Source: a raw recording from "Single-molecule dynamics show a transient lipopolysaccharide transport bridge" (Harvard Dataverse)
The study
The authors use single-molecule TIRF microscopy of bacteria (inferred to be live Escherichia coli) with one dye-labelled subunit of the lipopolysaccharide (LPS) transport machine, LptA, B, C, D or E. These proteins carry LPS from the inner to the outer membrane.

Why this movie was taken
It is one of many recordings made to track spots with and without a perturbation. Cells carry arabinose-inducible LptC(G153R), a mutant with disrupted binding to LptA; this is the control without arabinose. Yellow to white: labelled LptA (tag and dye unknown). Blue: cell bodies from one inverted phase-contrast still taken about 45 s earlier and repeated in every frame, so it cannot show change and may be offset. Single panel, 30.7 µm wide, 0.080 µm per pixel; 150 frames, 0.10 s apart, 0 to 15.2 s, the start of a 41 s recording. No stimulus during the movie. Only the coverslip side of cells is lit. It is a spot-rich crop, smoothed, background-subtracted, with fixed contrast and no bleach or drift correction. Spots may vanish by bleaching, blinking or leaving the lit zone; some may be dye on the glass. Brightness and spot counts cannot be compared between movies.

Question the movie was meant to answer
How do LptA spots behave over time in uninduced cells, as a baseline for induced ones?

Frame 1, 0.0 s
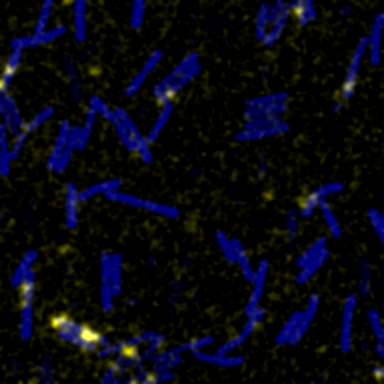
These rod-shaped cells, probably *E. coli*, must keep supplying LPS to the outer leaflet of their outer membrane. From other work, LptB2FG extracts LPS from the inner membrane using ATP hydrolysed by LptB. LptC receives it and passes it to LptA, a soluble periplasmic protein whose stacked β-jellyroll domains form a bridge to LptD, which inserts LPS together with LptE. LptA docked at both ends should be nearly immobile, held by two membranes and the cell wall between them; LptA released from LptC could diffuse in the periplasm or stay attached to LptD. Spot motion and persistence can therefore report bridge assembly. Without arabinose, LptC(G153R) should be largely absent, so native LptC should be free to hold LptA.

At the start, labelled LptA is detectable in only a few cells. The strongest signal lies toward opposite ends of one adjacent pair of rods, with weaker foci in several others, while most rods show nothing clearly above background. Sparse labelling or bleaching probably explains this better than missing LptA, which is essential. The brightest foci may contain several molecules, and signal beyond cell outlines could be dye on glass or offset from the earlier phase still. One frame cannot distinguish docked from mobile LptA.

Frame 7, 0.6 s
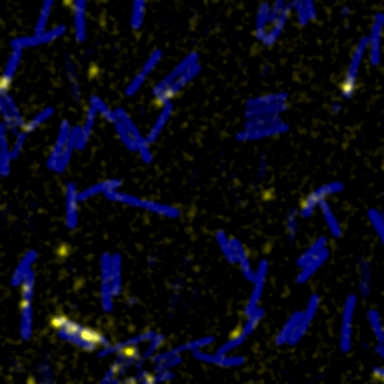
Some LptA stays put over these 0.6 s, as expected for molecules held in a bridge. In the brightest pair of rods, the foci toward opposite ends persist within about a spot width, and a focus near the end of a rod on the opposite side of the field also remains. A freely diffusing periplasmic protein should spread over much of a micrometre in this time, so these LptA molecules are probably confined. Docking to LptC and LptD would explain that, but so would attachment to slow LptD alone or clustering. Several spots away from any cell are just as stationary, probably dye on glass, so immobility by itself does not prove a bridge.

Fainter signal between the two bright foci changes from frame to frame, perhaps from mobile LptA or blinking. A focus on a rod at the top edge persists to 0.4 s, dims, then is missing at 0.6 s; bleaching, blinking or departure from the lit zone could explain this as well as undocking.

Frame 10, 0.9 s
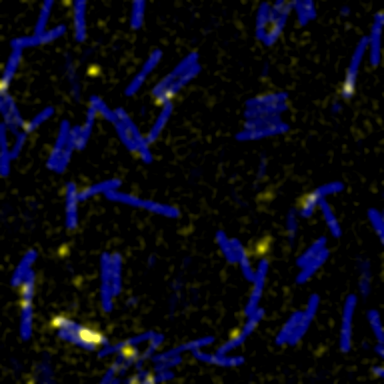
LptA seems to show two behaviours in these uninduced cells: some molecules stay confined while others may move. In the brightest pair of rods, the foci toward opposite ends still hold their places at 0.9 s, which continues to fit docked or otherwise anchored LptA. The signal between them, still a distinct patch at 0.6 s, has largely gone by 0.8 s, while the focus at the inner end looks broader and stronger. A mobile LptA could have joined that focus, but bleaching of one molecule and blinking of another would look the same.

On the bent rod, LptA signal begins as separate patches along the cell, gathers near the bend at 0.8 s, then spreads again. That shift, under a micrometre, suggests limited movement or unsynchronised blinking of several molecules.

A bright spot appears at 0.9 s just beyond a rod's tip, where only faint signal preceded it. Lying outside the outlines, it is probably dye on the glass rather than new bridge assembly.

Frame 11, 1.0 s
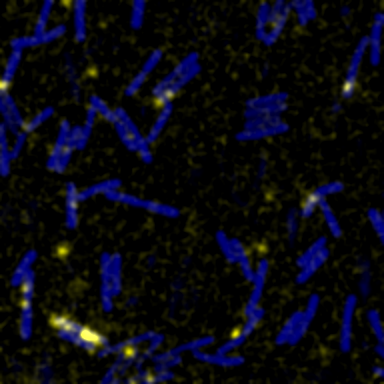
LptA at the outer end of the brightest pair of rods now looks less tightly confined. Its compact focus at 0.9 s has dimmed and broadened by 1.0 s, and a second patch lies roughly 1 µm farther along the rod. Covering that distance in 0.1 s would be plausible for LptA free in the periplasm, but far too fast for LptA carried on LptD in the outer membrane. Still, one molecule going dark as another lights up would look the same. The inner focus stays in place, so some LptA there is probably still anchored.

Two spots away from cells, including the one that appeared beyond a rod's tip at 0.9 s, fade sharply over the same interval. Dye probably on glass therefore flickers this fast without any transport machinery, which weakens the case for movement. Meanwhile, two foci on one rod and another at a rod tip elsewhere barely shift, as docked LptA should.

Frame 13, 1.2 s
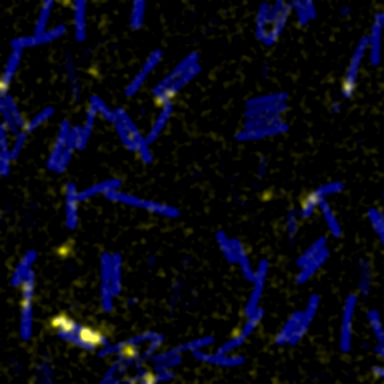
LptA at the outer end of the brightest pair now looks more like several confined molecules than one travelling along the cell. The focus that had dimmed and spread at 1.0 s is compact and bright again at 1.1 s, while the second patch, just under 1 µm inward, brightens in its own place. Both remain at 1.2 s, with signal bridging them. This weakens my earlier suggestion that one LptA had jumped between them: at least two labelled molecules are probably present, brightening and dimming independently, though short-range motion could add to the changing shape.

At the inner end, LptA keeps one fixed focus while a neighbouring lobe dims at 1.1 s and returns at 1.2 s. Return to the same site favours blinking of anchored LptA over undocking and replacement, without showing what anchors it.

Elsewhere, the focus at a rod tip holds still. The upper of two foci on another rod loses about a third of its brightness at 1.2 s but stays in place, as it did through a deeper dip at 0.5 s. Such dips in single 0.1 s exposures are ordinary dye fluctuation and cannot be read as bridge disassembly.

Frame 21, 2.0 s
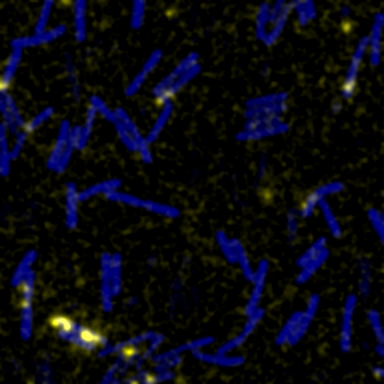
LptA remains confined at several cellular sites for another 0.8 s, and its changes in brightness look more like fluctuation at fixed places than transport along the cell. On the rod with two foci, the upper one recovers from its one-frame dip by 1.3 s, and both hold to 2.0 s without measurable movement. The dip was only partial, so it says more about the dye than about release and rebinding.

In the brightest pair, LptA at the outer end again occupies two sites. The inward one is weak at 1.6 s, strong at 1.7 s and still present at 2.0 s, while the focus at the pair's other end never leaves. Free periplasmic LptA should not stay this local, so anchoring is likely, but two seconds cannot separate full bridges from LptA on slow LptD.

An off-cell spot fades out by 1.6 s and another, appearing at 1.4 s within one frame, stays put, so dye on glass remains a confounder.

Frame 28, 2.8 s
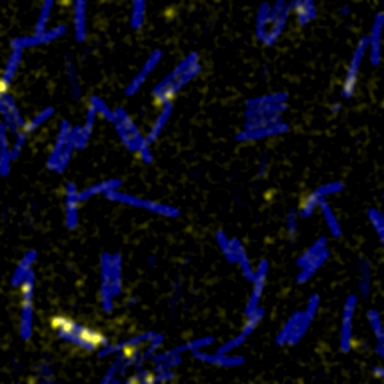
LptA in the brightest pair now persists at about four closely spaced sites, supporting several anchored molecules over one that travels. The lobe beside the inner focus, which dimmed and returned earlier, is strong again by 2.1 s and stays through 2.8 s. The two outer sites, just under 1 µm apart, vary in relative brightness but neither empties. Mixing of free periplasmic LptA should blur these sites together, so most of this signal probably comes from LptA held in bridges or on slow LptD.

Other cells show briefer appearances. LptA signal on the edge of a stacked group of rods is bright at 2.6 s, fainter at 2.7 s and gone by 2.8 s, perhaps a molecule passing through the lit zone, or a blink. In a cluster at the top edge, a focus appears by 2.2 s and remains, shifting at most about half a micrometre. Either could be new docking, but recovery from a dark state fits equally well.

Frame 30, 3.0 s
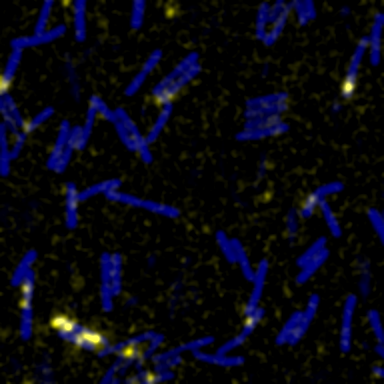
LptA stays localised at several cellular sites, but how long it remains visible there differs. At the rod tip where LptA has held still since early in the movie, its signal is faint and drawn out along the cell at 2.8 s, then bright and compact at 2.9 and 3.0 s. Mobile LptA being captured could sharpen the focus like this, but recovery of an anchored, blinking molecule is at least as likely because the site is familiar.

The focus in the top-edge cluster that I described as remaining is visible at 2.9 s but gone by 3.0 s, so it lasted only about 0.8 s. A short-lived dock is possible, but one disappearance cannot distinguish release from bleaching, blinking or departure from the lit zone.

In a chain of rods, a new LptA focus appears low down, where two cells meet. The site was at background until 2.7 s, is faint at 2.8 s and at full strength by 2.9 s, then keeps still. Arrival and docking of LptA would look like this, and so would a dark dye switching on. The brightest pair keeps its outer and inner sites, still favouring anchored LptA, whether in bridges or on slow LptD.

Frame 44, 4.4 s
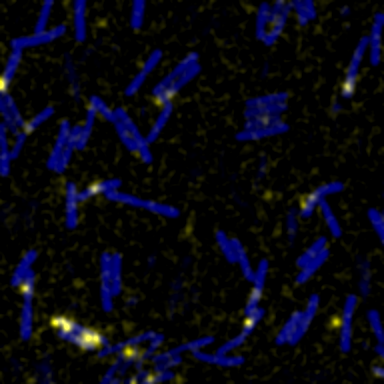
LptA stays confined at most established sites through another 1.4 s, while brief signals elsewhere hint at a more mobile fraction. On the rod with two foci, the lower one holds its place at steady brightness to 4.1 s, then drops to background between 4.1 and 4.3 s while the upper remains. So abrupt a loss without a displaced spot looks more like one dye bleaching than like LptA undocking and wandering off, though fast escape along the periplasm would also leave little trace.

The clearest candidate for mobile LptA is in the chain of rods: a focus where two cells meet at 4.1 to 4.2 s is missing at 4.3 s, and a fainter one lies about 1.4 µm away at 4.4 s. Free periplasmic LptA could cover that distance within a single cell, whereas LptA on slow LptD could not, but two unrelated molecules would look the same. The anchored focus farther down the chain barely shifts.

On the short rod of a T-shaped group, LptA is diffuse along the cell at 4.2 s and compact from 4.3 s, perhaps capture, though too recent to call docking.

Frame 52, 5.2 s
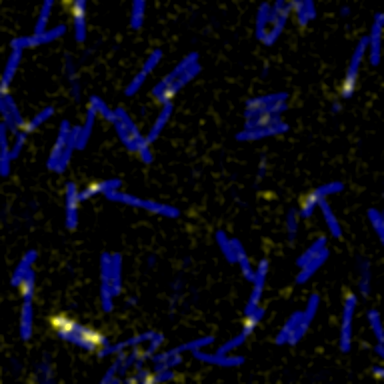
LptA held in place is now lost from some sites and newly kept at another. On the short rod of the T-shaped group, the focus that became compact at 4.3 s stays within about 0.2 µm and is still bright at 5.2 s, about a second. That strengthens the case for LptA captured from a diffuse state, although a dark molecule switching on remains possible. In contrast, the lower focus of the paired group of rods fades out around 4.8 to 4.9 s, and a strong focus among crossing rods beside the brightest pair drops to background within a single 0.1 s frame at 4.8 s. Neither leaves a displaced partner, so dye bleaching explains these losses better than bridge release.

In the chain of rods, the displaced focus seen at 4.4 s is gone at 4.5 s, when LptA lights about 0.6 µm up the upper rod from the junction lit at 4.2 s; it is lost by 4.8 s. These sites seem to lie on different rods, and periplasmic LptA cannot cross between cells, so one molecule cannot explain them all. The focus farther down the chain stays in place.

The brightest pair keeps its sites. On a rod at the top edge, a focus becomes clear at 5.1 s and stronger at 5.2 s. A bright spot beside another rod, probably dye on glass, disappears between 5.0 and 5.1 s without spreading, so abrupt loss of signal is not evidence of bridge release.

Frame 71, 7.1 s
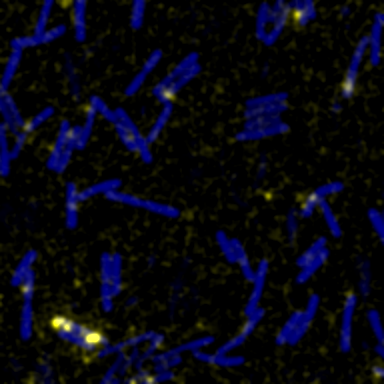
LptA now gives the nearest thing so far to a visible release. Low in the chain of rods, a focus that had kept still since 2.9 s is bright at 6.1 s, then dimmer and about half a micrometre away along the cell at 6.2 s, faint at 6.3 s and dark from 6.4 s. LptA leaving a bridge and moving off would look like this. Bleaching of the anchored molecule while a second one passed is the main alternative, because another faint signal lies on the chain at 6.1 s.

On the top-edge rod, LptA looks mobile. Its signal is gone by 5.3 s, and a focus at 6.2 to 6.7 s then changes position from frame to frame by about a quarter of a micrometre or more, often stretched along the cell, before vanishing by 6.8 s. That is too much movement for docked LptA, although several molecules lighting in turn cannot be excluded.

Other LptA is anchored. The focus on the T-shaped group's short rod disappears in one frame at 5.3 s, after about a second without travelling. On a zigzag row of rods, a new focus lights between 6.4 and 6.5 s and keeps its place. In the brightest pair, both outer foci hold, and the inner signal condenses into one compact focus by 7.1 s. LptA signal also returns in the top-edge cluster, faint at 6.5 s and bright at 7.1 s, too recently to call a bridge.

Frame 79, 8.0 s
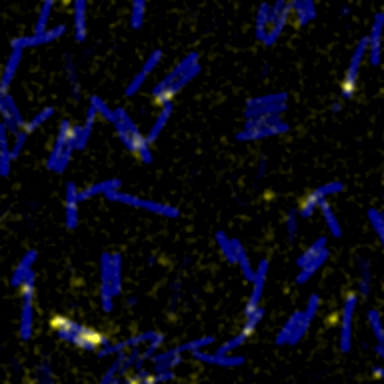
LptA signal appears at new anchored sites rather than simply returning to old ones. Low in the chain of rods, faint stretched signal at 7.1 s gives way to a compact focus at 7.2 s that then keeps still. It lies about 0.7 µm from the site lost near 6.2 s, far more than either focus moved while visible, so it is not the same anchored molecule lighting again. LptA released at one site and captured at another is possible, but after nearly a second of darkness a different molecule is at least as likely. On the zigzag row of rods, another focus switches on at 7.9 s and holds.

In the brightest pair, the inward of the two outer sites falls to about half its brightness between 7.1 and 7.2 s and does not recover by 8.0 s, as expected if some of its dyes bleach. The inner signal alternates between compact and elongated, weakening my suggestion that a captured molecule sharpened it.

The top-edge cluster's LptA leaves its position by 7.2 s, too brief to support a stable bridge. In the paired group, the lower focus lost near 4.8 s relights at 7.9 s at the same site, which favours a molecule emerging from a dark state over new docking. A spot beside another rod, probably dye on glass, also lights at 7.9 s.

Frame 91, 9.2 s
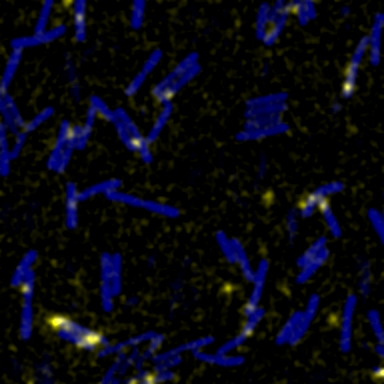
LptA in the chain of rods now shows anchored and loosely held behaviour side by side. The lower focus keeps its place throughout, as docked LptA should. The upper, 1.6 to 1.9 µm away on the neighbouring rod, wanders over about half a micrometre near the cell's end and is alternately compact, as at 8.2 s, and stretched along the cell. That range is larger than expected for a complete bridge. LptA on the inner-membrane complex alone, or a few molecules fluctuating close together, could give it. Because the two foci seem to lie on different cells, neither feeds the other.

The relit lower focus in the paired group of rods is gone again by 8.6 s while its neighbour remains, so LptA at that site is intermittently visible rather than lastingly docked anew. On the zigzag row, both recent foci hold their places, extending the evidence for anchored LptA. On the top-edge rod, LptA flashes near the rod's end at 8.5 s.

At 9.2 s, LptA appears on the rod beside the bent one while the bent rod's signal persists, so it is probably a separate molecule newly visible, not one that moved. A spot beside another rod, probably dye on glass, vanishes and returns twice, so repeated recovery in place need not involve release and redocking.

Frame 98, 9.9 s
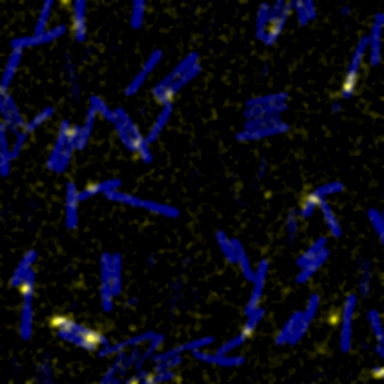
LptA keeps its long-lived sites for another 0.7 s, while a more mobile fraction shows around them. Near the rod tip, a second LptA signal lies about 1.5 µm up the cell at 9.3 s, then closer at 9.4 s and about 0.9 µm from the tip by 9.5 s, while the tip focus itself never moves. One molecule drifting toward an anchored one would look like this, though separate molecules lighting in turn could too.

In the chain of rods, the lower focus holds throughout, but the upper flares at 9.3 and 9.6 s, is faint and about half a micrometre farther up the cell at 9.7 s, then sinks to near background by 9.8 s. Loosely held LptA moving off fits, as does dimming of one molecule beside another.

LptA on the rod beside the bent one is lost by 9.5 s, after about 0.3 s, while the bent rod's signal persists and gathers near its bend. That is too brief to support a stable bridge, and transfer between separate cells would not explain it. On the top-edge rod, LptA near mid-cell is displaced by about half a micrometre between 9.4 and 9.6 s, then seen again farther along at 9.9 s, fitting the movement seen there earlier.

Off-cell spots, probably dye on glass, flicker just as quickly.

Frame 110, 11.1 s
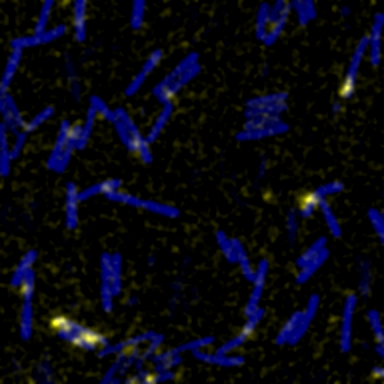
One LptA signal now looks mobile on an intermediate timescale. On the short rod of the T-shaped group, it lies about half a micrometre farther along the cell at 10.1 s than at 9.9 s, hovers there, is dark at 10.6 s, then resumes and is displaced again at 11.1 s, just over 1 µm in all. Taken as one molecule, its steps correspond to roughly 0.2 µm² per second. That is in the range measured for E. coli inner-membrane proteins [PMC4276291], whereas the outer-membrane receptor FepA stays within about 0.2 µm [PMC5147803]. LptA carried by the inner-membrane complex without an LptD link is therefore a reasonable guess, but neighbouring molecules lighting in sequence remain possible. LptA on the top-edge rod also shifts by about half a micrometre near 11.0 s.

Anchored LptA behaves differently. The brightest pair keeps both ends occupied, and the rod-tip focus dims at 10.5 and 10.9 s but recovers in place each time. The persistent focus of the paired group weakens from 10.7 s without a displaced partner, giving no sign of undocking. LptA on the bent rod becomes brighter and more compact from 10.7 s, perhaps through another molecule lighting there. An off-cell spot flickers and is dark again at 11.1 s.

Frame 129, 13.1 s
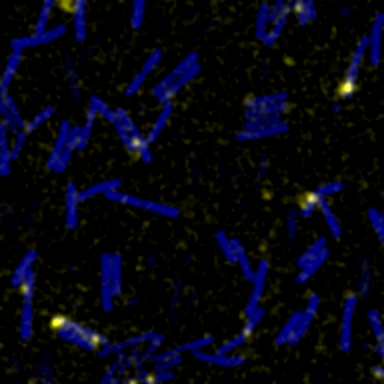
LptA on the short rod of the T-shaped group switches from mobile-looking to still. The signal that seemed to be travelling is last seen at 11.2 s. A compact focus then appears within one frame at 12.1 s, about 0.9 µm back along the cell, does not move measurably while visible, and is gone by 13.0 s. It sits within about 0.2 µm of the place where LptA was held from 4.3 to 5.2 s. A docking site that captures LptA repeatedly could explain that, as could one anchored molecule that is mostly dark. The gap of nearly a second means the mover cannot be shown to have been captured.

On the zigzag row, a focus that had kept its place since 6.5 s vanishes in a single frame at 11.7 s, over five seconds after it lit. Bleaching is the simplest reading, because nothing is seen moving away. LptA then lights on a neighbouring rod of that row at 12.9 and 13.0 s.

In the brightest pair, an extra patch lights between the ends at 12.0 s and fades by 12.4 s. The inner signal then shrinks while the outermost stays bright, probably as some anchored molecules bleach or blink. The rod-tip LptA dims until 12.0 s, then recovers in place. An off-cell spot lasts about a second before vanishing, so dye on glass can mimic a brief dock.

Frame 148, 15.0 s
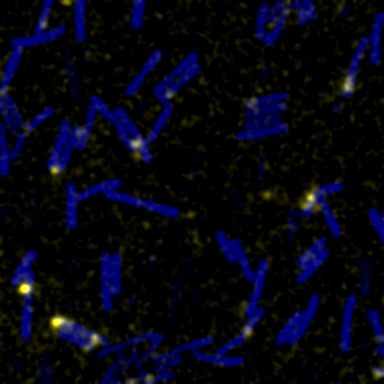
LptA on one rod of the zigzag row gives another clear candidate for movement. First seen near the rod's upper end at 12.9 s, it is stretched and dim at 13.5 to 13.8 s, then compact and bright at 14.2 and 14.3 s, just over 1 µm along the same cell. Docked LptA should not travel this far, and free periplasmic LptA should cross the cell much faster, so transport with the inner-membrane complex is a reasonable guess. Gaps in the track leave room for separate molecules.

The sharpest change at an anchored site is at the upper focus of the old two-focus rod, where two rods meet. It had been steady since the start, becomes much brighter in one frame at 13.2 s, dims at 13.6 to 13.9 s, then stays bright from 14.1 s without moving. Capture of another LptA could add signal, but the dip and recovery in place fit a second, blinking molecule just as well. The rod-tip LptA is dimmer after 13.7 s, stretching slightly along the cell by 15.0 s.

In the brightest pair, the outer site holds while the inner signal spreads at 13.4 s and is compact again by 14.1 s. LptA at the edge of the stacked rods is bright at 14.7 s but faint by 15.0 s, too brief to call a dock. These uninduced cells thus show LptA confined for seconds at several sites, consistent with bridges or with LptD attachment, and some that moves.

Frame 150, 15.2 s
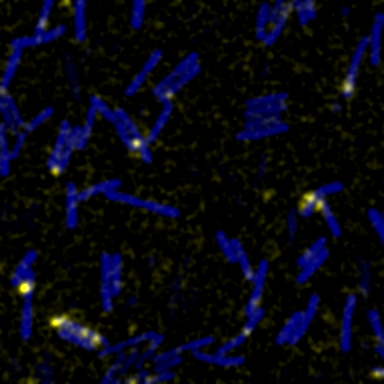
LptA keeps its anchored sites to the end of the clip, and the last 0.2 s brings only small, fast changes around them. The bright focus where two rods meet and the outer end of the brightest pair do not visibly move. At the pair's other end, a second patch is distinct by 15.2 s about 1 µm inward while the inner focus remains, so a separate molecule becoming visible fits better than one moving. The rod-tip LptA that looked stretched at 15.0 s is compact again, weakening my suggestion that it had gained motion.

Beside the bent rod's persistent signal, a separate lobe brightens at 15.1 to 15.2 s, about 0.3 µm from where LptA lit on the neighbouring rod at 9.2 s. It may therefore belong to that neighbour rather than to LptA moving around the bend. In the chain of rods, the lower focus holds while signal returns near the upper site at 15.1 s and then weakens. The stacked-rod signal is gone by 15.1 s, confirming its brevity. The baseline is therefore durable confinement, brief appearances and a few signals that seem to travel; LptA alone cannot separate bridges from LptD attachment.

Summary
LPS must cross the periplasm to reach the outer leaflet of the outer membrane. From other work, LptB2FG extracts it using ATP and passes it through LptC to LptA, whose β-jellyrolls bridge to LptD/E. LptA docked at both ends should barely move, while free LptA should spread within a fraction of a second.

Here, several cellular LptA sites lasted all 15.2 s: the outer end of the brightest pair, a rod tip, the bent rod and the upper focus of a two-focus rod. Others were held for seconds, as in the zigzag row (6.5 to 11.6 s) and the chain of rods (2.9 to 6.1 s, then from 7.2 s about 0.7 µm away). Well-isolated foci kept still to within about 50 nm, no looser than dye on the glass. The two-focus rod's upper site brightened sharply at 13.2 s without moving. A minority of LptA seemed to travel 0.5 to 1.2 µm along a cell, and some appearances lasted under a second. Several losses took one or two frames, as bleaching or blinking would. Bridge assembly or disassembly was never shown directly; the closest was the chain focus, displaced about half a micrometre at 6.2 s before going dark.

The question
Partly. In uninduced cells, LptA shows confinement lasting seconds, brief signals, and a smaller class that looks mobile. The frames at 0.0, 1.2, 5.2, 9.9 and 15.2 s show the long-lived sites, best at the rod tip and the pair's outer end. The mobile class is clearest on the T-shaped group (9.9 to 11.2 s), the zigzag row (12.9 to 14.3 s) and the top-edge rod (5.2 to 12.0 s).

The movie does not give bridge lifetimes. Gaps can be blinking, bleaching or departure from the lit zone, and off-cell spots, probably dye on glass, also persist and flicker. Bridges and LptA on slow LptD look alike here, because motion within a small patch faster than the 0.1 s exposure would be averaged out. Without induced cells, it says nothing about the effect of LptC(G153R).

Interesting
1. Several durable LptA sites lie near cell ends or where cells meet. Bridges might be retained at poles, where the envelope is probably less dynamic. Low confidence: few cells, and the outline still may be offset. Map foci along many cells with a live membrane marker, and compare LptD and LptC.

2. LptA on the T-shaped group's short rod and on a rod of the zigzag row each seemed to shift about 1.2 µm in 1.3 to 1.4 s, roughly 0.2 to 0.3 µm² per second. That is in the range of E. coli inner-membrane proteins [PMC4276291], whereas the outer-membrane receptor FepA stays within about 0.2 µm [PMC5147803]. LptA might be carried by the inner-membrane complex without an LptD link. Modest confidence, since separate molecules could light in turn. Use sparser labelling, brighter dyes and two-colour tracking with LptC or LptB.

3. The same spot on the T-shaped group's short rod held LptA for about a second at 4.3 and again at 12.1 s. A docking site may be reused, or one anchored molecule may be mostly dark. Low confidence. Two-colour imaging with LptD would tell whether the site persists while LptA is replaced.

4. One pair held several LptA sites within a few micrometres while most rods showed little. Bridges could cluster, or a leakier envelope could admit more dye. I am fairly sure of the unevenness, unsure of its cause. Count bleaching steps, stain for envelope damage, and compare with a genetically encoded fluorescent tag that folds in the periplasm.

